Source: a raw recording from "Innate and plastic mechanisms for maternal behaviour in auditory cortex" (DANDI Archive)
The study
The authors imaged calcium in excitatory or inhibitory neurons of the auditory cortex of female mice while playing pure tones, recorded pup distress calls, or calls morphed in tempo. They ask how much of the cortex's sensitivity to pup calls is innate, and how experience with pups and oxytocin shape it.

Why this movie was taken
It is one of many recordings made to measure neuronal responses to sounds in animals with different pup experience. This one is from mouse EV27 (C57BL/6), a virgin female co-housed with a mother and litter; left auditory cortex, in vivo. Pure tones in half-octave steps were played, but their times are not stored, so no brightening can be matched to a tone. Two-photon imaging of a calcium indicator (type not stated) in excitatory neurons; cells brighten as calcium rises with firing. One grey panel, scale not recorded. The clip is an excerpt (raw frames 627-860 of 910), 0 to 59.14 s, 232 frames about 0.26 s apart. A 3-frame running mean (0.8 s) blurs fast changes; slight spatial smoothing, fixed contrast, gamma 0.7. Motion and bleaching are not corrected; the picture may be rotated or mirrored. The excerpt was not chosen for its content and may be uneventful.

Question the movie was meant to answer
Do excitatory neurons in this field change brightness during the tone session, and if so which ones, when, and together or separately?

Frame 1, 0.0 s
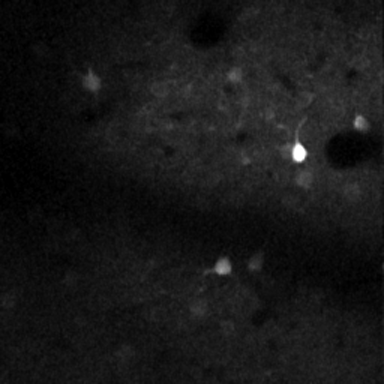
This is a patch of living auditory cortex in which excitatory neurons, probably layer 2/3 pyramidal cells, carry a calcium indicator. When such a neuron fires, voltage-gated channels admit calcium, the indicator brightens within a fraction of a second, then fades over about a second or more as pumps and buffers clear the ion. In mouse auditory cortex generally, tone responses are sparse and variable, and neighbours often prefer different frequencies; the recording asks which of these cells become active during the tone session, and whether they do so together. Without tone times, it cannot say what drove them.

At the start, most of the tissue is dim: a faint neuropil of dendrites and axons surrounds weakly visible somata. One neuron far outshines the rest, its soma saturated and a thin dendrite traceable from it; another with a short process, one beside a large dark profile and a few fainter cells stand out moderately. The round dark profiles are probably blood vessels, which exclude the indicator, and the broad dark band is probably the shadow of a vessel above. A bright, evenly filled soma may be firing, or may simply hold much indicator or have calcium-loaded, unhealthy cytoplasm; only change over time can separate these.

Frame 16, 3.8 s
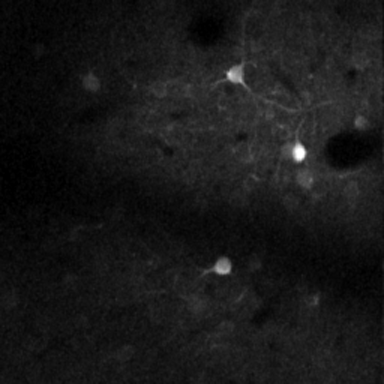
One excitatory neuron near the upper vessel has just fired, probably in a burst: its soma was faint through 3.1 s, then by 3.8 s it shines along with several dendrites, one apparently running far toward the large vessel. Back-propagating spikes opening calcium channels along the dendrites, together with synaptic input, would explain calcium rising in both compartments within about 0.7 s, a step slightly blurred by the averaging.

The pale soma below the brightest neuron brightens at about the same time, and a small source at the lower right had already risen near 2.3-2.8 s. Fine processes elsewhere fill in at 3.8 s too, probably from wider dendritic or axonal activity, since quiet somata and vessels keep their sharpness.

Other cells are going the other way. The soma beside the large vessel, the upper-left cell and the faint neighbour of the lower bright cell dim gradually, as if clearing calcium from earlier firing. The lower bright cell rises by about a third near 1.3 s and falls back, so it too is active. The brightest neuron loses some of its saturated area after about 1.5 s, so its brightness is not fixed. Activity is mostly staggered.

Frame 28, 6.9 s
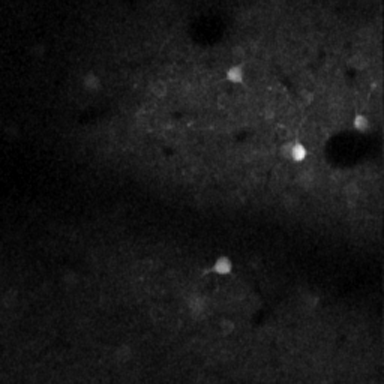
The neuron near the upper vessel is now recovering from its burst, while several other somata become active in its wake. The first cell is brightest at about 4.4 s. Its long dendrites then fade from view by about 5.4 s, but the soma dims only slowly and is still well above its pre-burst level at 6.9 s. Thin dendrites have much membrane for little volume, so pumps can clear their calcium sooner than the soma's. Further spiking could also be holding the soma up.

The cell beside the large vessel reverses its earlier dimming, roughly doubling by 5.4 s and then staying bright, which suggests renewed firing about a second after its neighbour. The upper-left soma rises by about half to a peak near 4.6 s, and the lower bright cell by about 40 per cent to 5.1 s, before both subside. This loose cluster of rises within about a second could reflect common input, though the cells do not peak together.

The pale soma below the brightest neuron peaks near 4.1 s and then fades. Fine processes come and go, including one near the vessel-side cell, probably as separate dendrites or axons fill and clear.

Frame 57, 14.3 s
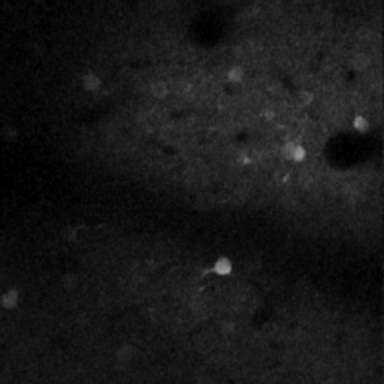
Activity now passes through several more excitatory neurons, and the brightest neuron loses much of its signal. The lower bright cell flares with its processes at about 8 s and then subsides, riding a transient on a high baseline. By 9.5 s a previously faint neuron left of the brightest one lights up about fivefold with its dendrites, as if it burst, while the upper-left cell and two faint lower somata also rise within about half a second. This is the tightest shared activity yet, perhaps from common input. By 10.8 s a neuron at the far lower left, on the field's edge, fires in its turn, dendrites included, then fades over several seconds. The thin dendrite descending beside the brightest neuron brightens briefly near 12 s, while that neuron is dimming.

The brightest neuron declines gradually from saturation while the soma touching it stays visible, which argues against focus loss; it is probably clearing calcium after sustained firing, perhaps with some spikes continuing. The upper-vessel cell keeps fading, whereas the vessel-side cell rises again near 7.4 s and remains bright, suggesting continued firing.

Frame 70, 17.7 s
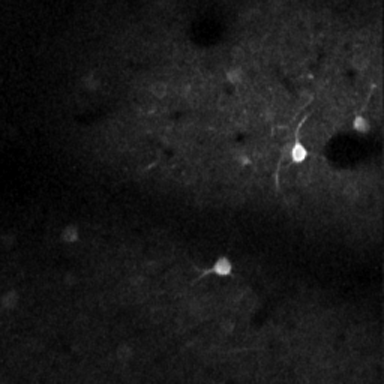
The formerly brightest neuron fires again, probably in a strong burst. Its soma keeps fading until about 15.4-15.9 s, recovers slightly by 16.6-17.2 s, then saturates at 17.7 s as calcium fills its ascending dendrite. This fall and steep return fit clearance followed by renewed spiking. The soma now has a bright rim around a dimmer centre, as expected when the nucleus excludes the indicator. That argues against the unhealthy, calcium-filled cell considered at the start.

Other cells were active beforehand, each at its own time. The lower bright cell rises by about half near 14.6 s, together with the neuron left of the brightest one, which more than doubles by 15.1 s and subsides. The vessel-side soma brightens by about two thirds near 16.4 s. A soma at the lower left appears by 16.6 s and starts to dim, while the far lower-left and upper-left cells fade.

The soma touching the bursting cell does not change; it is only outshone. A dendrite descending beside the pair also fills at 17.4-17.9 s, but it brightened near 12 s while the brightest neuron was fading, so it probably belongs to another cell.

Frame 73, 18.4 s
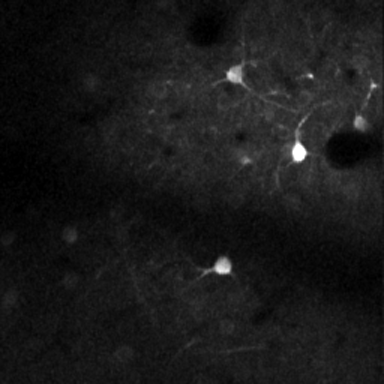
The neuron near the upper vessel fires a second burst, joining the one already under way in the brightest neuron, and the recruitment spreads. Its soma is pale at 17.7 s, climbs steadily through 17.9 and 18.2 s, and by 18.4 s stands out with several dendrites, including the long one it showed at 3.8 s. Recovery followed by a similar response shows that this cell can be repeatedly recruited, probably by synaptic drive strong enough to send spikes back into its dendrites.

The lower bright cell rises in the same half-second, by about half. Fibres near the bottom, a process by the vessel-side cell and a bright spot on another process in the upper tissue all fill too, and the background neuropil brightens slightly. So many simultaneous gains, while quiet somata and vessels stay unchanged, suggest shared input across the patch.

The brightest neuron gains still more calcium: its dimmer nuclear centre disappears by 18.2 s, though display saturation may hide it rather than the nucleus filling. The upper cell follows it by roughly half a second, but at 3.8 s it fired while the brightest neuron was losing signal, so the pairing is not fixed. The lower-left somata show no new burst.

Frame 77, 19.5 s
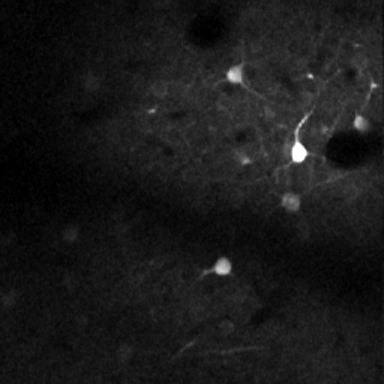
Another excitatory neuron, below the brightest one, now becomes active, extending the run of recruitment. Its soma is barely distinguishable at 18.4 s, emerges at 18.7 s and climbs about fourfold by 19.5 s, consistent with calcium entry during a short burst. It is not the pale soma that faded by 6.9 s, which lies closer to the brightest neuron. Its rise follows the upper-vessel cell's by roughly half a second, which could reflect shared input, local excitation or chance.

The upper-vessel cell peaks near 18.9 s; its long dendrite retracts from view while its soma stays bright, much as after its first burst. The brightest neuron's saturated area keeps growing and fine basal dendrites appear beneath it, which points to continued firing. The vessel-side soma rises again to about 19.2 s, and the fibres near the bottom reach their peak.

The lower bright cell peaks by about 18.5 s and begins to recover, and the lower-left somata continue to dim, without joining in.

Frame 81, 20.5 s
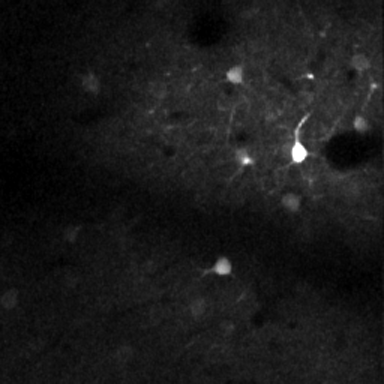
The neuron left of the brightest one fires its strongest burst so far, as recruitment continues through the patch. Its signal nearly triples from 19.2 to about 20.3 s and then holds, with a thin process emerging from its compact bright part, much as at 9.5 s. The paler round body beside it rises less, so the bright part could be a dendrite base, or a second, overlapping cell.

Over the same second, faint somata begin to rise at the upper right, upper left, left edge and below the lower bright cell, and a bright spot on a process in the upper tissue gains more calcium. Meanwhile the upper-vessel cell's long dendrite and the two fibres near the bottom fade. Because quiet somata and vessels look the same throughout, these gains and losses are better explained by many cells and processes at different phases of activity than by a focus shift.

The upper-vessel soma and the one below the brightest neuron dim, consistent with calcium clearance after their bursts, while the brightest stays saturated.

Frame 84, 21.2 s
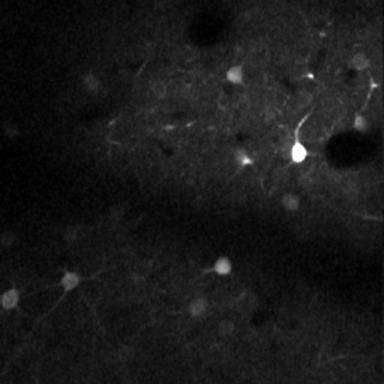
Two neighbouring excitatory neurons at the lower left now fire almost together, the tightest pairing so far. The left-edge soma, only faint at 20.5 s, climbs through 20.7 and 21.0 s. Its neighbour, indistinguishable from the neuropil at 20.5 s, follows within about a frame and at 21.2 s stands out with several thin dendrites, as expected if spikes spread back into them. Both somata show a brighter rim around a dimmer centre, probably cytoplasm around a nucleus that excludes the indicator. Shared input is plausible, but local excitation or chance could also explain the pairing, and the averaging makes the lag uncertain. The left-edge cell is the one that fired near 10.8 s, when this neighbour stayed dark, so the pairing is not obligatory.

The faint soma below the lower bright cell more than doubles over the same half-second, making a third participant, and beads along a process in the upper-left tissue brighten as well. The brightest, upper-vessel and lower bright neurons show no new burst.

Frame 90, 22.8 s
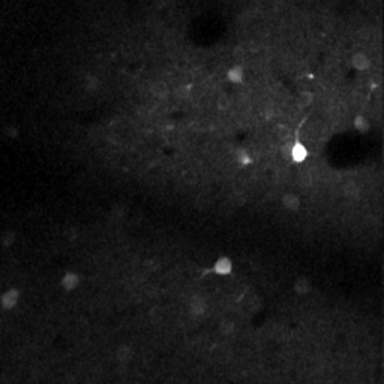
The two lower-left neurons reach their peak near 21.5 s and are now recovering without a visible second burst. The right-hand cell loses its dendrites first, mostly by 22.0-22.3 s, while both somata dim gradually and remain well above the neuropil at 22.8 s. Calcium clearing faster from thin dendrites than from somata would explain this, as after the upper-vessel cell's bursts.

Small, separate responses follow elsewhere. A pale soma in the shadowed band rises to about 21.8 s, another at the far left edge by 22.5 s, and one at the lower right begins to rise by 22.5 s. Each has its own onset and later decay, so these look like weak firing in different cells rather than a coordinated response or a shift of the focal plane.

The brightest neuron stays saturated over a slightly smaller area while its ascending dendrite fades, as if its calcium is beginning to fall. The compact bright part left of it dims too, along with the process beside the vessel-side cell, and the upper-vessel and lower bright somata show no new burst.

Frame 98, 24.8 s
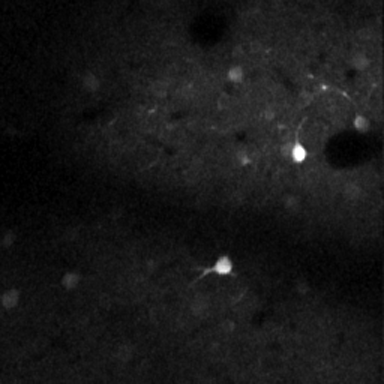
The lower bright neuron fires again, with its largest rise so far, while a curved dendrite that appears to join the vessel-side neuron fills with calcium. The lower bright soma gains about four-fifths between 22.8 and 24.6 s and shows longer, forked processes from about 23.6 s, as expected if spikes spread into its dendrites.

Two beads on the arc show by 23.6 s; by 23.8 s it is nearly continuous. The arc peaks around 24.1 s, then thins by 24.8 s while the vessel-side soma, modestly brighter, stays up. A faint limb also leads toward the brightest neuron's ascending dendrite, which brightens at the same moment, so the arc's ownership is uncertain. It could instead be another cell's dendrite passing through. The vessel-side cell's other process fades as the arc appears, so the two do not act as one branch system.

The lower-left pair and the neuron left of the brightest one continue to dim, consistent with clearance. The brightest neuron's saturated area shrinks by about a third, so its calcium is probably falling.

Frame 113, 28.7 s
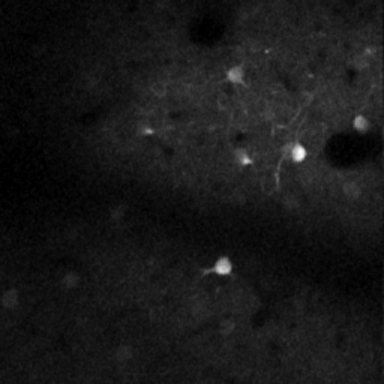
The vessel-side neuron fires first in this interval, and the neuron left of the brightest one follows about a second later. The vessel-side soma rises by about three-quarters from 25.8 to 27.1 s, a short process standing out above it, then dims. The neuron left of the brightest one is faintest near 26.6 s, brightens by 27.4 s and triples by 28.2 s. A small new source in the upper-left tissue rises with it, absent at 26.6 s, bright by 27.4-27.9 s and weaker at 28.7 s. Its small size suggests a dendrite or the edge of a soma, so this need not be two whole cells responding to shared input.

The upper-vessel neuron is beginning another burst: its soma brightens from about 28.4 s and short dendrites show by 28.7 s. The dendrite descending beside the brightest neuron appears at 25.6 s, fades and returns with it at 28.7 s.

The brightest neuron leaves saturation by 28.7 s, consistent with slow calcium clearance. The lower bright cell stays high until about 27 s and then subsides, and the lower-left pair fades.

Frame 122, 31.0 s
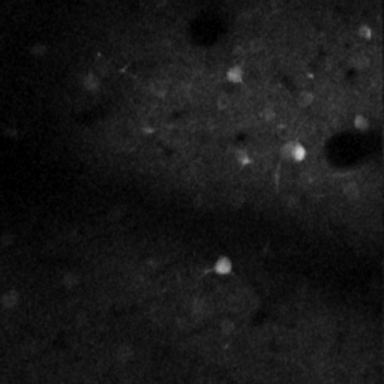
Several neurons become active within about a second and a half, led by a weaker burst of the upper-vessel cell. Its soma doubles by 29.2 s with short dendrites, then decays; its long dendrite fills only faintly. A neuron at the far upper right, near the edge of the field, follows: absent at 28.7 s, it emerges by 29.2-29.4 s, peaks about fivefold brighter near 30.2 s and then fades. The upper-left soma more than doubles to the same time, and faint somata at the far upper left and below the lower bright cell rise briefly. Common input is plausible for this cluster, but the cells peak at different moments.

A process below the large vessel also doubles, peaking at about 29.7 s and almost gone by 31.0 s. Nothing visibly connects it to an active soma, so it may be another cell's dendrite or axon.

The descending dendrite, strongest near 29.2-29.4 s, curves into the paler soma touching the brightest neuron, yet that soma barely brightens. It may belong to a cell out of the plane. The brightest neuron keeps dimming, and the neuron left of it and the small upper-left source subside, consistent with clearance.

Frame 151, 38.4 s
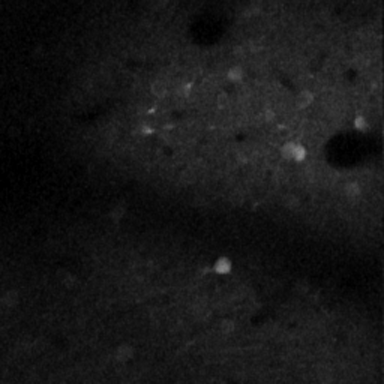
The patch becomes quieter, but single excitatory neurons still fire in turn. The lower bright cell is the strongest: it rises by about two thirds to 33.0 s, its forked process filling out, then subsides. The brightest neuron recovers slightly at 33.5 s as its ascending dendrite reappears, then fades until by 38.4 s it barely outshines the soma touching it. That neighbour changes little, so calcium clearance explains the decline better than focus loss. The two rises overlap and could reflect weak shared input.

Other responses are separate. The left-edge cell rises weakly near 31.7 s, a small soma below the brightest neuron at 33.8 s, and a pale soma at the lower right near 34.8 s. The vessel-side cell more than doubles at 37.1 s, probably from renewed firing. The neuron left of the brightest one, the upper-vessel cell and the far upper-right cell dim, the last vanishing by about 34.8 s.

In the upper-left tissue, two neighbouring small processes peak at different times, one at 32.3 s and the other at about 36.4 s. They are probably dendrites or axons active independently.

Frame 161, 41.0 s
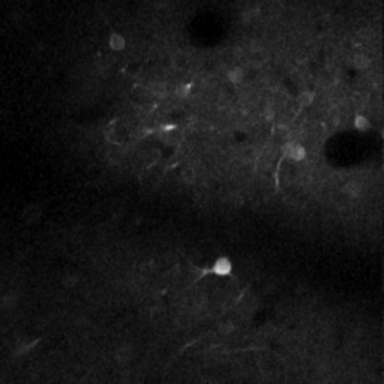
The lower bright neuron fires again, as a small dendrite-like process in the upper-left tissue gains calcium. The soma climbs from about 39.7 s and is still rising at 41.0 s; its forked process is already bright by 40.5 s. The upper-left process grows over the same interval, so shared input is possible, though the two lie far apart.

A far upper-left soma responds separately, emerging by 39.7 s, reaching about four times its resting signal at 40.2 s and then holding. Its brighter rim around a dimmer centre suggests cytoplasm around an indicator-free nucleus, and its abrupt rise is probably a short burst. A process at the far lower left follows by 40.2 s, with no visible soma to identify its owner.

The dendrite below the brightest neuron appears around 38.9-39.2 s, nearly vanishes, then returns strongly at 41.0 s, while the paler soma it seems to join does not brighten. It is therefore probably driven by another, unseen cell, or active locally. Fibres near the bottom also fill in brief episodes. The brightest neuron keeps dimming, without renewed firing.

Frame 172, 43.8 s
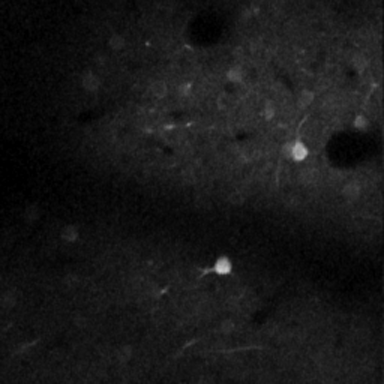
The formerly brightest neuron fires again after a long quiet decline, probably in a new burst. Its soma is still pale at 43.3 s, but by 43.8 s it is bright, with its ascending dendrite refilled and a brighter rim around a dimmer, probably nuclear, centre. The soma touching it does not rise and the descending dendrite fades, so two adjacent cells behave independently. The earlier decline was therefore recovery, not loss of the cell.

The lower bright cell had completed its own burst first, peaking near 42.2 s at more than twice its resting signal and then subsiding. The upper-left process peaks near 41.5 s and then fades, while a second spot in line with it emerges from 42.0 s and is clearest around 42.5-42.8 s. These may be stretches of one dendrite, or two fibres, filling in turn. The far upper-left soma dims gradually, consistent with calcium clearance, and the vessel-side soma dims while a process above it appears. A pale soma left of the lower bright cell, in the place of the one active near 16.6 s, roughly triples by 43.5 s, probably from weak firing slightly before the burst.

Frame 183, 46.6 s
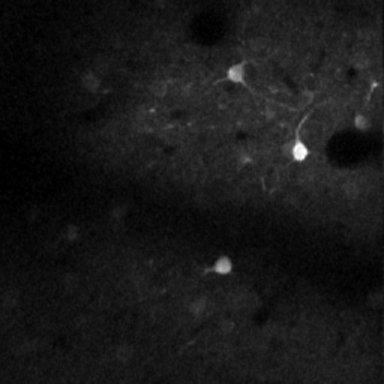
The neuron near the upper vessel bursts again while the brightest neuron takes on more calcium, repeating their overlap at 17.7-18.4 s. The upper cell is pale through 45.6 s, rises by 46.1 s, and by 46.6 s shows three dendrites, including the long one seen in its earlier strong bursts. The brightest neuron holds a plateau after its 43.8 s burst, then climbs by more than half in step with the upper cell and nears saturation at 46.6 s as its ascending dendrite fills, which suggests further spiking. The paler soma touching it does not follow. A second overlap, this time almost simultaneous, makes shared input or coupling more plausible, though two instances could still be chance.

Before this, other cells respond singly: the neuron left of the brightest one rises modestly near 44.3-45 s, the vessel-side soma by over a half near 45.1 s, and the faint soma below the lower bright cell at 45.1 s. A short beaded process near the pale soma above the brightest neuron appears at 44.8 s and has largely gone by 46.1 s, and an upper-left spot peaks around 45.1-45.6 s, probably from local dendritic activity. The fibres near the bottom fade and the lower bright cell dims slightly.

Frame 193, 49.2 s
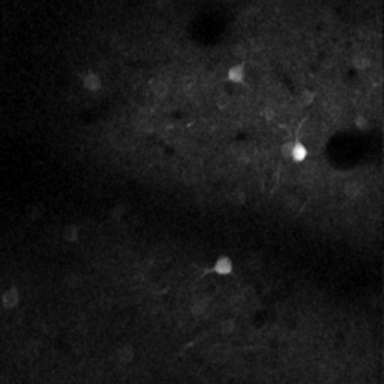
The upper-vessel neuron holds its calcium for about a second and then recovers, while two other excitatory neurons probably become active separately. Its long dendrite fades from view by about 47-48 s, but its soma stays near its peak until about 48 s before dimming, so some firing may continue. Faster clearance from the thin dendrite fits the difference. The brightest neuron keeps gaining until about 47.9 s, then loses most of its saturated area by 49.2 s, suggesting that calcium clearance has begun.

The upper-left soma rises by 48.4 s, with short processes around it, then holds. A left-edge soma, barely visible at 48.6 s, stands out by 49.2 s with a brighter rim around a dimmer centre. It is the left-edge cell that fired at 21.2 s, now without a clear response from its former partner.

The descending dendrite is strong at 47.1-47.6 s, yet the paler soma it seems to join does not brighten with it, so another cell or local dendritic activity is the likelier source. The vessel-side soma dims as its nearby process fades.

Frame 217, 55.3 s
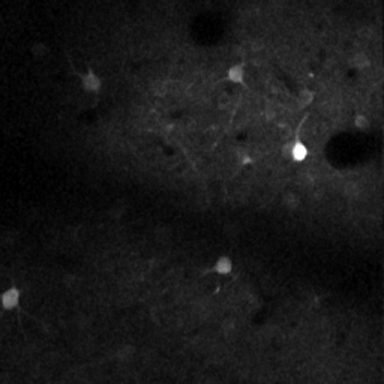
Several widely separated excitatory neurons rise together by 55.3 s, another shared episode, though narrower than the one around 17.4-19 s. The left-edge cell had already fired by 50.2 s, filling its dendrites, then dimmed through 54.3 s. It now brightens again with its dendrites, as the upper-left soma more than doubles, the upper-vessel soma starts to climb and the compact source left of the brightest neuron reappears. Common synaptic input is plausible; quiet somata and vessels stay unchanged, so a focus shift would not explain it.

The brightest neuron follows a different course. Its saturated soma enlarges by 52.2 s and its ascending and finer basal dendrites fill, indicating another burst that interrupts the clearance under way at 49.2 s. The soma below it also rises by 52.2 s, then fades, probably a brief response overlapping that burst. By 55.3 s the brightest neuron's dendrites have thinned. The lower bright cell rises modestly to 50.4 s and then declines without joining at 55.3 s, so the shared event is selective.

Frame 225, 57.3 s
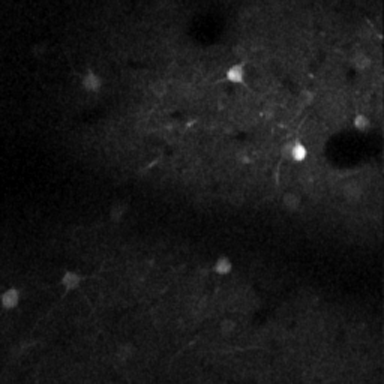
The neuron near the upper vessel fires another strong burst, so its rise at 55.3 s was the start of this response. Its soma climbs more than threefold to a peak near 56.1 s as the long dendrite toward the large vessel fills. The dendrite has mostly gone by 57.1 s while the soma dims only slowly, as after its earlier bursts. A process beneath the large vessel brightens and fades with it, as one there did during the weaker burst near 29 s, but not during the burst at 46.6 s. It may therefore belong to another neuron that sometimes shares the same input.

The broader shared rise breaks up. The left-edge and compact sources fade, and the brightest neuron's saturated area shrinks, suggesting clearance. The upper-left soma dips and then recovers by 57.3 s. The left-edge cell's former partner appears only by 57.1 s, then shows several dendrites, probably from its own burst; their near-synchrony at 21.2 s is therefore not fixed. The vessel-side soma about doubles.

The descending dendrite returns briefly without its pale soma brightening, as before.

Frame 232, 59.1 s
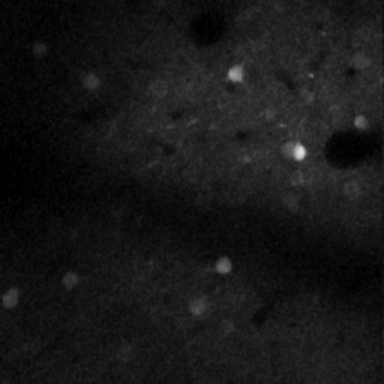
Most active excitatory neurons are recovering as the clip ends, with no large shared burst. The upper-vessel soma dims gradually and loses its remaining short dendrites, the brightest neuron's saturated core disappears by about 58.4 s, and the left-edge soma fades, all consistent with calcium clearance. The upper-left soma peaks once more near 57.9 s and then dims. The left-edge cell's partner loses its dendrites by 58.4 s, soon after its burst, while its soma lingers.

A few weaker responses still begin. A soma below and to one side of the lower bright cell nearly triples by 58.9 s, its largest rise in the clip, and pale somata at the far upper left and below the brightest neuron brighten at the end. The descending dendrite and the fibres near the bottom meanwhile fade. The soma touching the brightest neuron stands out more only because its neighbour has dimmed.

Across the clip, individual neurons fire repeatedly, mostly staggered, with some clusters of shared rises whose membership varies. Without tone times, evoked and spontaneous activity cannot be separated.

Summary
Excitatory neurons in auditory cortex admit calcium when they spike, and the indicator brightens until the ion is cleared. Here a sparse set became active repeatedly against mostly dim tissue. The upper-vessel neuron probably burst five times (3.8, 18.4, about 29, 46.6 and 56 s), the third weakly; each strong burst revealed a long dendrite. The brightest neuron began saturated, faded, rose steeply at 17.7 s, declined until about 43 s, then rose again at 43.8, 46.6 and 52.2 s. The lower bright cell rose repeatedly, most strongly near 8, 18.5, 24.6, 33 and 42 s. Two lower-left cells brightened almost together at 21.2 s, but in the 50s the left-edge cell rose twice before its partner did at 57.1 s. The broadest recruitment ran from about 17.4 to 21 s; smaller clusters came near 9.5, 29 and 55 s. By 59.1 s most were fading. Quiet somata and vessels kept their appearance, so focal movement explains little of this.

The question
The movie answers it partly. Some excitatory neurons clearly change brightness: the upper-vessel cell is faint at 0.0 s and bright with dendrites at 18.4 s, while the brightest cell falls well below saturation and has risen again at 43.8 s. Changes are mostly staggered, with occasional clusters. The upper-vessel and brightest cells rose together near 18 and 46 s, but near 29 and 56 s the latter was dimming; at 3.8 s it was too, though saturation could hide a small response. The left-edge cell also fired at 10.8 s without its partner. Shared input therefore remains plausible but unproven. Whether tones drove anything cannot be judged without tone times.

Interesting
1. The brightest neuron clears more slowly than its neighbours. Once out of saturation near 28.7 s it decays with a time constant of about 6-7 s, against roughly 2-3.6 s in the other bursting cells measured, and small rises interrupt it at 33.5 s. Dwindling firing may explain it; strong buffering by much indicator could too. I am fairly sure of the difference, unsure of its cause. Cell-attached recording with imaging would test this.

2. The upper-vessel cell's long dendrite fades within about one to two seconds while its soma stays bright, after every strong burst. Faster dendritic clearance is plausible, but a thin process also drops below visibility sooner. Faster imaging with a calcium-insensitive marker would separate these.

3. A dendrite descending beside the brightest neuron brightens by itself near 12, 17.9, 29, 41 and 47.6 s, while the pale soma it seems to join barely changes. It may belong to a neuron above or below the plane, or be active locally. I am confident that it changes, not whose it is. Tracing it through a stack of depths, then imaging it with its parent soma, would test this.

